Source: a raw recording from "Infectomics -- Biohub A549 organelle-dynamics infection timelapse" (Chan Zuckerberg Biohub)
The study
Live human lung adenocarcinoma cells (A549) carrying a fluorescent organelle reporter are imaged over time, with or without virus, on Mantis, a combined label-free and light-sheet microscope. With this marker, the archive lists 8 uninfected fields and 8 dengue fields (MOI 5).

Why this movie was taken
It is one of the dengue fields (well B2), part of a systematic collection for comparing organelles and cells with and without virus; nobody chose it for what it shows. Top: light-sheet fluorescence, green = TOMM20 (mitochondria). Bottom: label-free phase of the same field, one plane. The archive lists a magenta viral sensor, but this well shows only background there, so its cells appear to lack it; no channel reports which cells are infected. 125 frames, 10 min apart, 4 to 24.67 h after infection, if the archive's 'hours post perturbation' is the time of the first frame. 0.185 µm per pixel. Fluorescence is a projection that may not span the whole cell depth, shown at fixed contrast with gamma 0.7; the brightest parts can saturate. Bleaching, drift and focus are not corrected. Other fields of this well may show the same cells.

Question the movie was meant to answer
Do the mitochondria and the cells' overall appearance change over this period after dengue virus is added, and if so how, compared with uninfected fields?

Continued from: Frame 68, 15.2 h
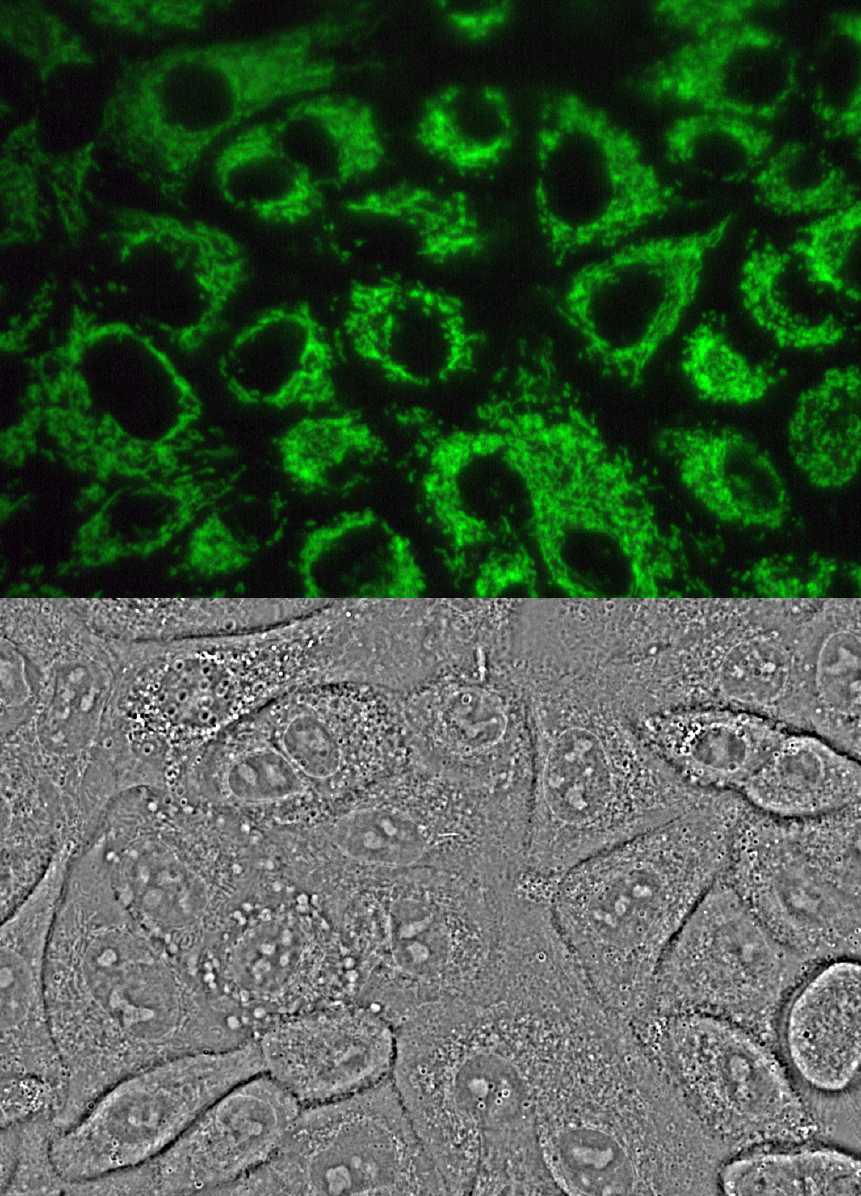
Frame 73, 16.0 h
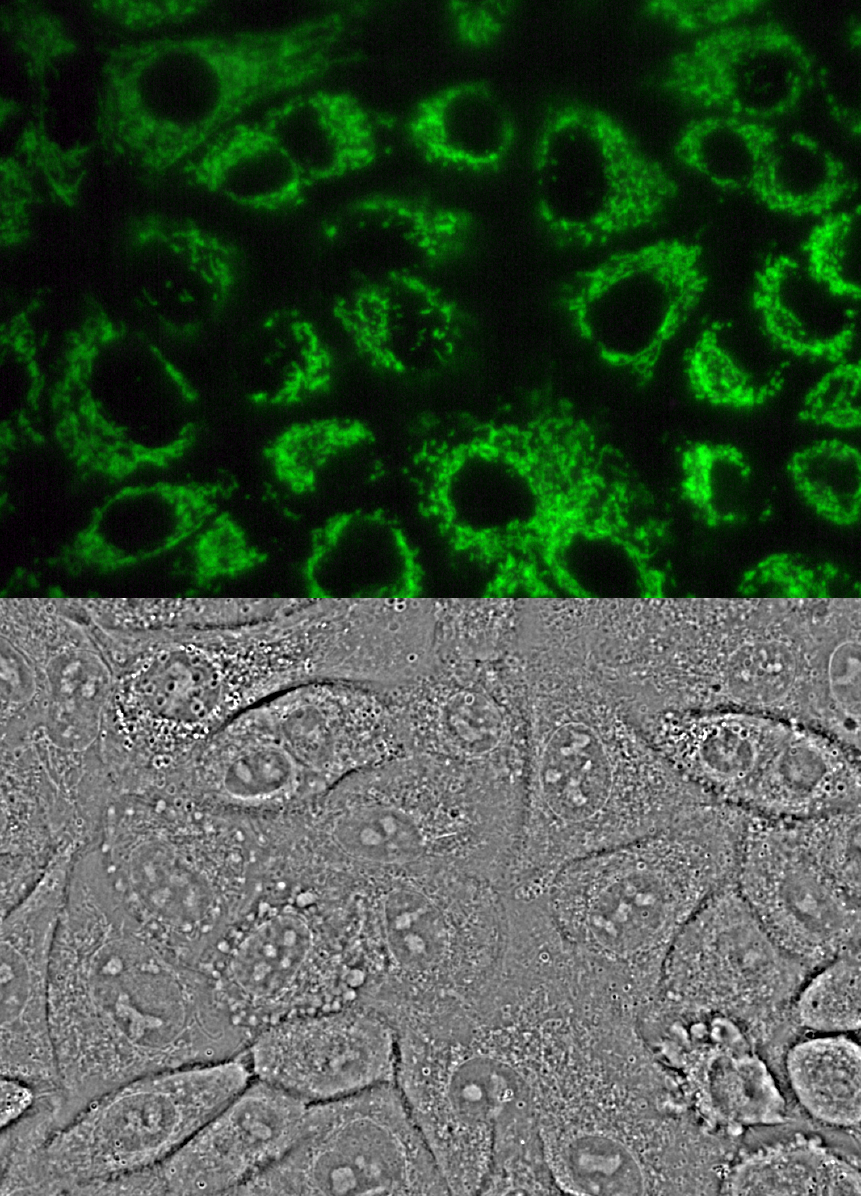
One interphase cell below the right-hand group abruptly starts what looks like apoptosis, the first probable death seen here. It is spread with an intact outline at 15.8 h. By 16.0 h its margin has shrunk into large, irregular blebs, and its mitochondria have condensed into a bright, one-sided cap. A dark nuclear region persists, unlike the mitochondrial spread of earlier mitoses, so caspase-driven actomyosin contraction is likelier than division. Dengue could be the trigger, but a single death in a cell of unknown infection status cannot show that; recovery or breakup over the next frames will test the reading.

Its round neighbour at the right edge divides by 15.7 h. Mitochondria ring a clear centre in the lower daughter by 16.0 h, probably a re-forming nucleus.

The polygonal cell withdraws its point, so that polarisation was transient. Some longer peripheral tubules are visible in the binucleate cell at 15.8 h, but its typical mitochondrial length barely changes over the interval, so neither renewed fusion nor further fission is evident there.

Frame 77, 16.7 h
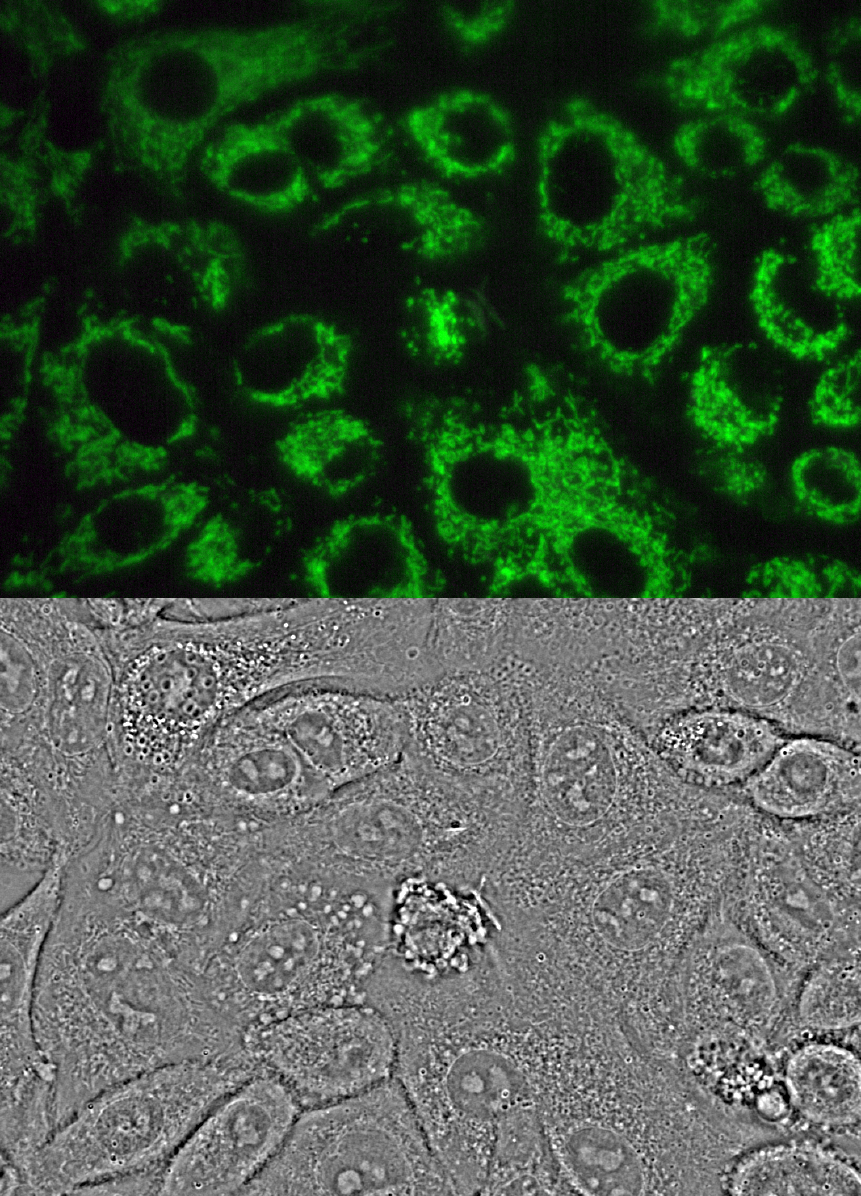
A second cell now enters what looks like apoptosis, while the first breaks down without recovering. The cell dying beneath the right-hand group rounds into a ball of blebs by 16.2 h, then shrinks to a cluster of vesicles by 16.7 h; its TOMM20 signal dwindles to a dim, granular patch. This strongly supports death over division.

The new case is probably the first pair's lower daughter. It is still flat at 16.3 h, with short, punctate mitochondria over its nuclear area, but within 10 min it contracts into a densely blebbed ball with its mitochondria packed into a bright clump. Fission and BAX-driven permeabilisation often accompany apoptosis, though this cell's mitochondria have looked short on and off for hours. Dengue is one possible trigger; imaging stress or ordinary turnover are others.

The vesicle-covered neighbour survives with fewer vesicles and an intact nucleus. The older upper-right pair separates into two tapered cells. The binucleate cell keeps some long tubules. Mitochondria across the field are on average shorter than at the start, but no more so than in uninfected fields of the same age, so this is not a step toward death.

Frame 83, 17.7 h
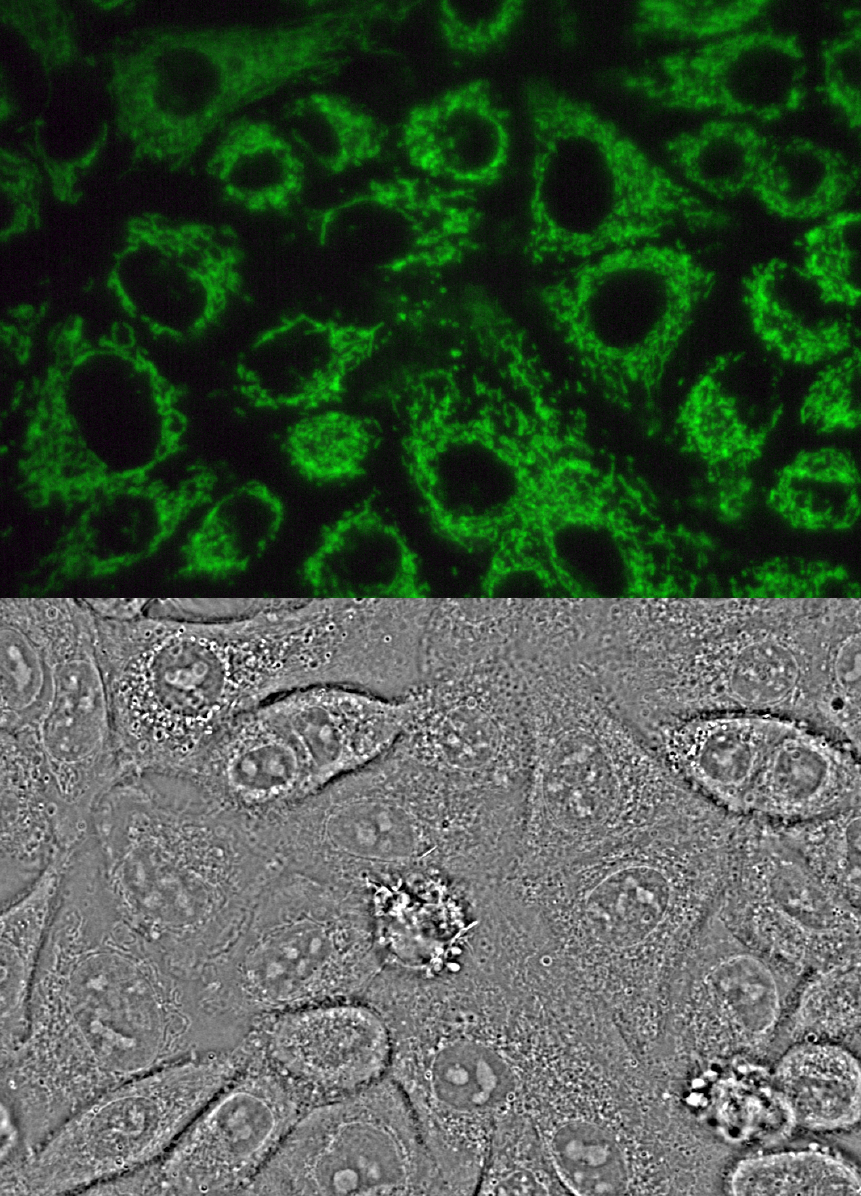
The binucleate cell appears to expand into the space left by its dying neighbour. From 17.0 h its mitochondria reach toward the corpse as thin, separate tubules, a few approaching its base by 17.5 h. Neighbours commonly spread beneath an apoptotic cell as it is extruded, and microtubules probably carry mitochondria into the new lamella. The corpse stays a blebbed ball, while its bright TOMM20 clump becomes streaked at 17.3 h and is gone by 17.5 h. Either the mitochondria broke down or the corpse lifted out of the light sheet. The earlier corpse also persists, so neither dead cell has been cleared.

Both cells of the second pair lose nearly all their vesicles by 17.7 h, suggesting resorption or shedding, and their nuclei stay intact.

The older upper-right daughters draw back under one smooth, steep outline with two nuclei, probably by renewed adhesion and contraction. At lower left, the repeatedly contracting daughter becomes a compact oval, with mitochondria covering its nuclear area; mitosis is possible, as is greater cell height. Living cells elsewhere keep perinuclear networks with some long tubules, so mitochondrial collapse is confined to the dying cells.

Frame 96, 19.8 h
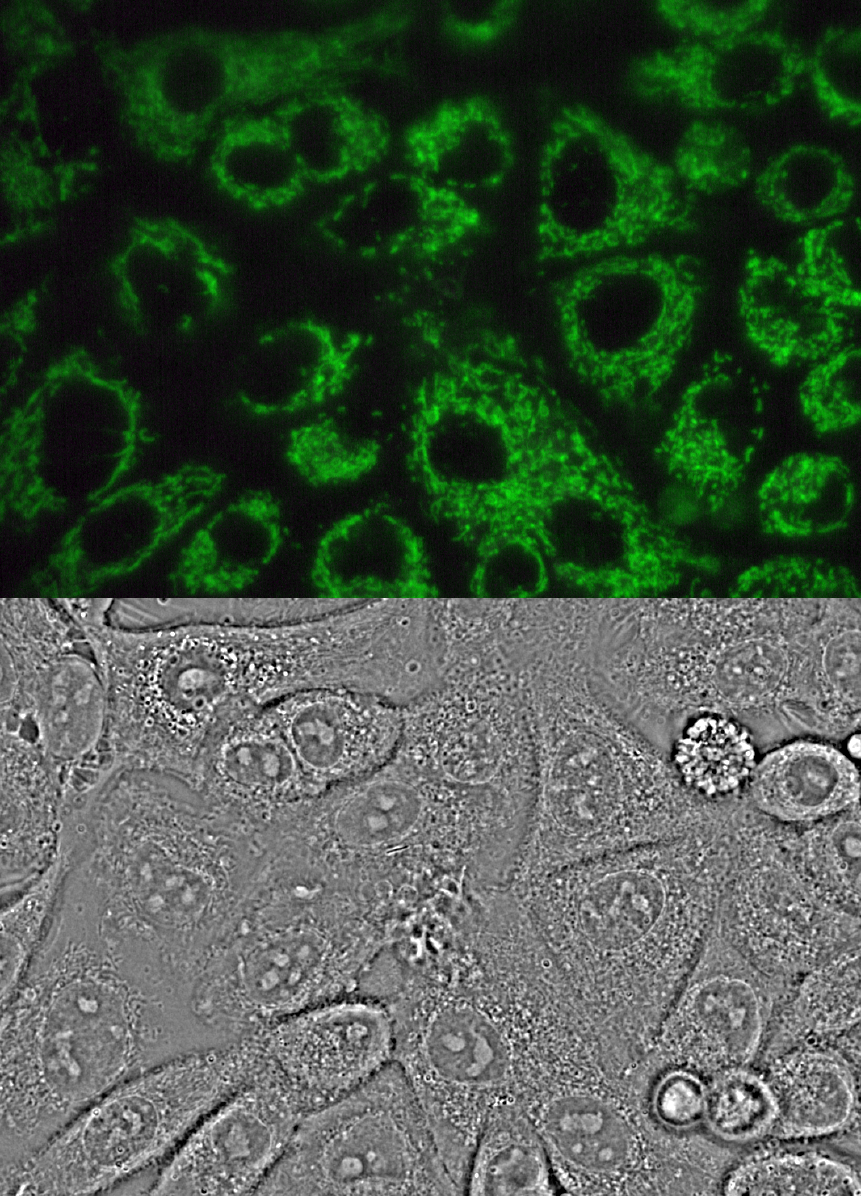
A third cell now enters probable apoptosis: the inner daughter of the older upper-right pair. The sisters draw apart by 18.3 h, and this one still has a clear, mitochondria-ringed nucleus at 18.7 h. By 19.2 h it has thrown out large blebs and its TOMM20 signal has dimmed; by 19.8 h it is a compact ball of vesicles over a diffuse haze. Its sister keeps an intact nucleus and mitochondrial ring. All three probable deaths began after about 15.8 h, which is suggestive of late dengue damage but too few to attribute.

The central corpse collapses to a small vesicle cluster by 18.3 h, through shedding or uptake by neighbours. The lower-right corpse becomes two smooth spheres, probably large apoptotic bodies or swollen remnants.

The binucleate cell's mitochondria advance until 18.3 h, then lie nearer its nuclei and look shorter by 19.8 h, so that outward transport was temporary. The lower-left compact oval has a visible nucleus and never divides, making the mitosis I considered at 17.7 h unlikely.

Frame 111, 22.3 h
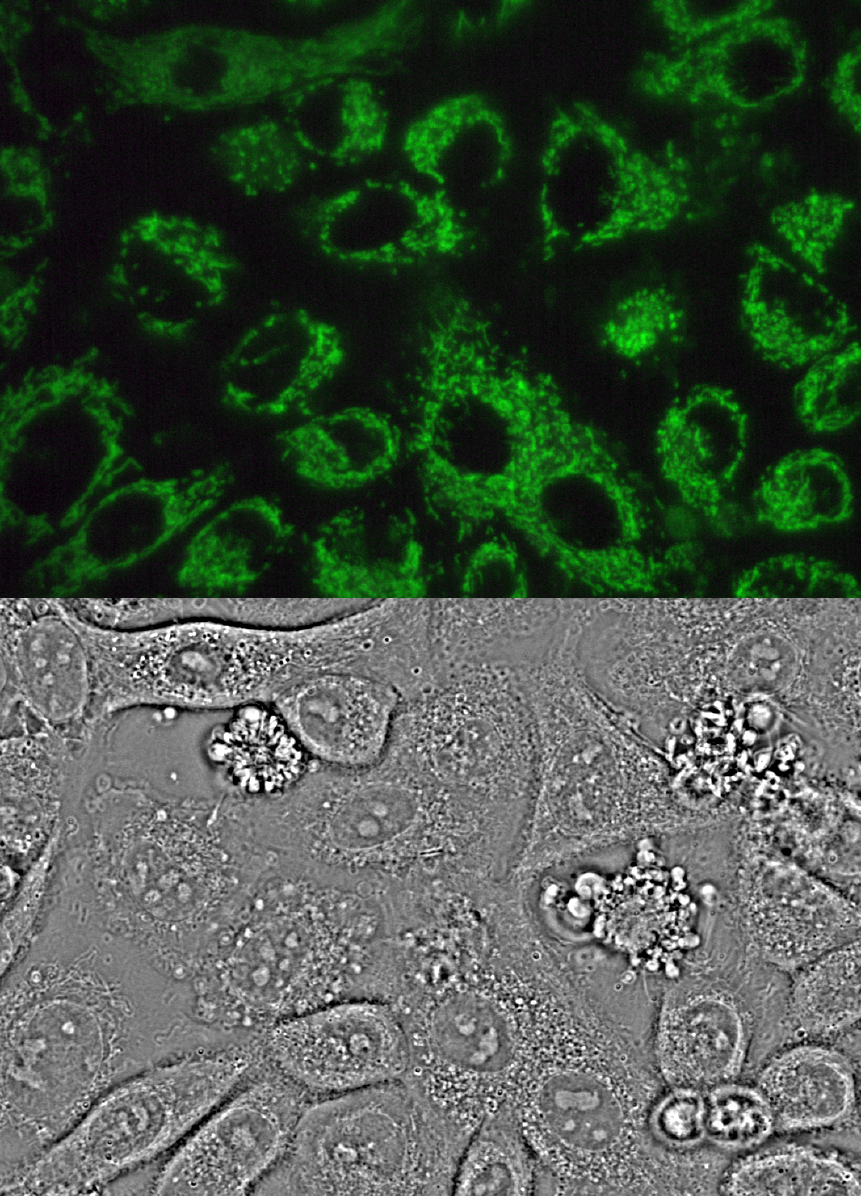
Cell death now dominates this field: three more cells enter probable apoptosis, and none visibly divides. By 20.0 h the surviving sister of the upper-right pair has contracted into a blebbed ball. By 20.3 h the left of the two small touching cells near the top does the same, leaving its TOMM20 signal a dim, granular patch, while its partner keeps an intact nucleus and mitochondria.

The polygonal cell at centre right is the most informative case. It keeps tubules around a clear nucleus at 21.5 h, but by 22.0 h it has torn back to retraction fibres and blebs, with mitochondria packed into a bright clump that is punctate by 22.3 h. Prolonged fragmentation is therefore not a necessary prelude to death here; mitochondrial collapse probably accompanies rapid caspase-driven contraction.

The two upper-right corpses loosen into scattered vesicles. The binucleate cell and lower-left cells retain extensive networks. Six deaths since 15.8 h strengthen the case for late viral damage. Uninfected fields filmed with the same frame interval show few or no deaths and continued division at these hours, which makes phototoxicity alone an unlikely cause.

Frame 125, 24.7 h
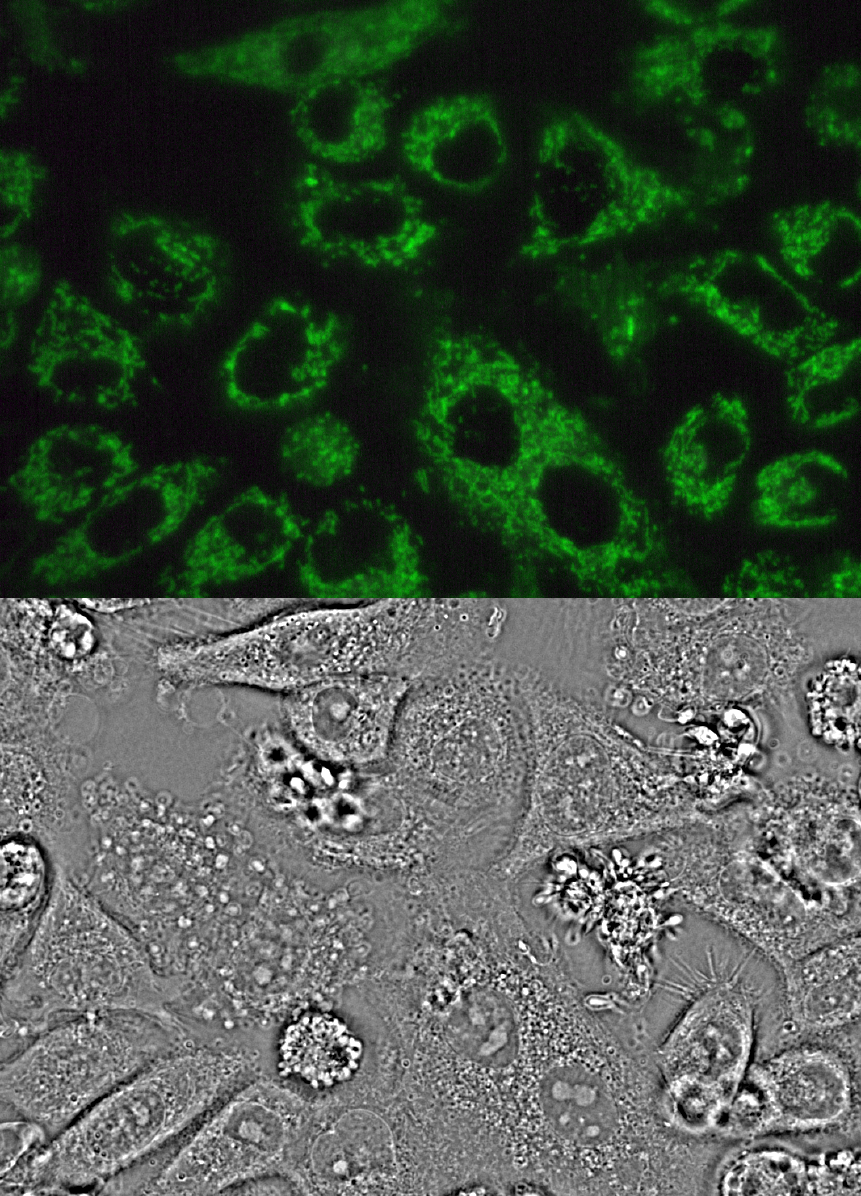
Death and division now run side by side. Next to the binucleate cell, the compact oval lower-left cell keeps a mitochondrial ring around its nucleus until 23.5 h, blebs by 23.8 h and becomes a vesicle-covered ball with dim, granular TOMM20 by 24.3 h, again with no long fragmented phase beforehand. Cells at the top edge and the upper-right edge become blebbed by 22.7 h, and one at the top-left corner by 23.3 h, so at least ten cells have probably died since 15.8 h.

By contrast, the large flat cell at lower left rounds from 24.0 h, is a smooth sphere by 24.2 h, cleaves at 24.5 h and is two flattening daughters with mitochondria-ringed nuclei by 24.7 h. Mitosis has therefore not been shut down across the field.

The polygonal cell's bright clump disperses into haze with a few puncta, consistent with mitochondrial breakdown. The two spheres at lower right come to overlap a living neighbour, possibly being engulfed.

The binucleate cell still holds a dense network, but its TOMM20 signal is less than half as bright as at the start. Late death is the main trend; uninfected fields of this age show almost none, which points to infection, although no channel marks infected cells.

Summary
These A549 cells organise TOMM20-labelled mitochondria around their nuclei and send tubules into the thin cytoplasm. From about 5 to 16 h they cycle actively, with roughly ten divisions, several at field edges and less certain. In the clearest (5.7 to 6.8 h), the cell rounds, its mitochondria shorten and enter the former nuclear area, it cleaves, and its daughters rebuild nuclei and perinuclear networks. Known CDK1-driven fission probably explains the shortening. Sisters re-spread at different rates, some contracting again.

From 15.8 h, death becomes prominent. A cell at lower right blebs and shrinks, a daughter of the first division follows by 16.5 h, and at least ten cells are probably apoptotic by 24.7 h. Their mitochondria clump or become dim and granular only as the cells contract. No clear division is seen between 15.7 and 24.5 h, when one cell cleaves. The binucleate cell survives with a dense but dimmer network.

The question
Overall appearance clearly changes, and the change differs from uninfected fields. Blebbed corpses and gaps accumulate here and in two other dengue fields, while three uninfected fields show little corpse-like material and, in the one followed most closely, a single death with divisions continuing after 16 h. Phototoxicity alone is therefore an unlikely cause. In the other dengue well, whose cells carry the viral sensor, most nuclei are sensor-positive by 14 h, so infection is probably widespread here too.

Mitochondrial shortening is not specific to dengue. Mean connected tubule length falls from about 6.9 to 4.6 µm here, and from 6.4–7.2 to 4.5–5.0 µm in the uninfected fields; dimming explains part of it. Networks in living cells stay perinuclear. TOMM20 brightness in labelled areas does differ: it halves in three dengue fields (falls of 46–51%) but drops 15–38% in uninfected ones. Bleaching probably contributes in both; the extra loss could reflect dying cells or reduced reporter supply. All uninfected fields come from one well and infected cells are unmarked here, so the link to dengue is strong but not proven.

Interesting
First, at least four dying cells were probably daughters of divisions seen here, dying about 10 to 14 h after cleavage; both upper-right sisters died about an hour apart. Sisters might inherit a shared viral load or stress state. Confidence is low because many cells had divided. Lineage tracking with a viral RNA or NS3 reporter, in infected and uninfected fields, would test it.

Second, one pair carried abundant bright vesicles for hours after dividing at 7.3 h, lost nearly all by 17.7 h and had plenty again at 24.7 h, while both nuclei stayed intact. They could be persistent blebs or vacuoles. Somewhat similar vesicles rim one uninfected cell at 10 h, so they need not be viral. Membrane and endosome dyes with annexin V would distinguish them.

Third, the granule-filled cell at the top shows hazy TOMM20 signal at 6.8, 10.0, 16.0 and 24.7 h. Reporter may spill into its cytosol, but thickness and defocus are at least as likely. Confocal stacks with an independent matrix marker would decide.

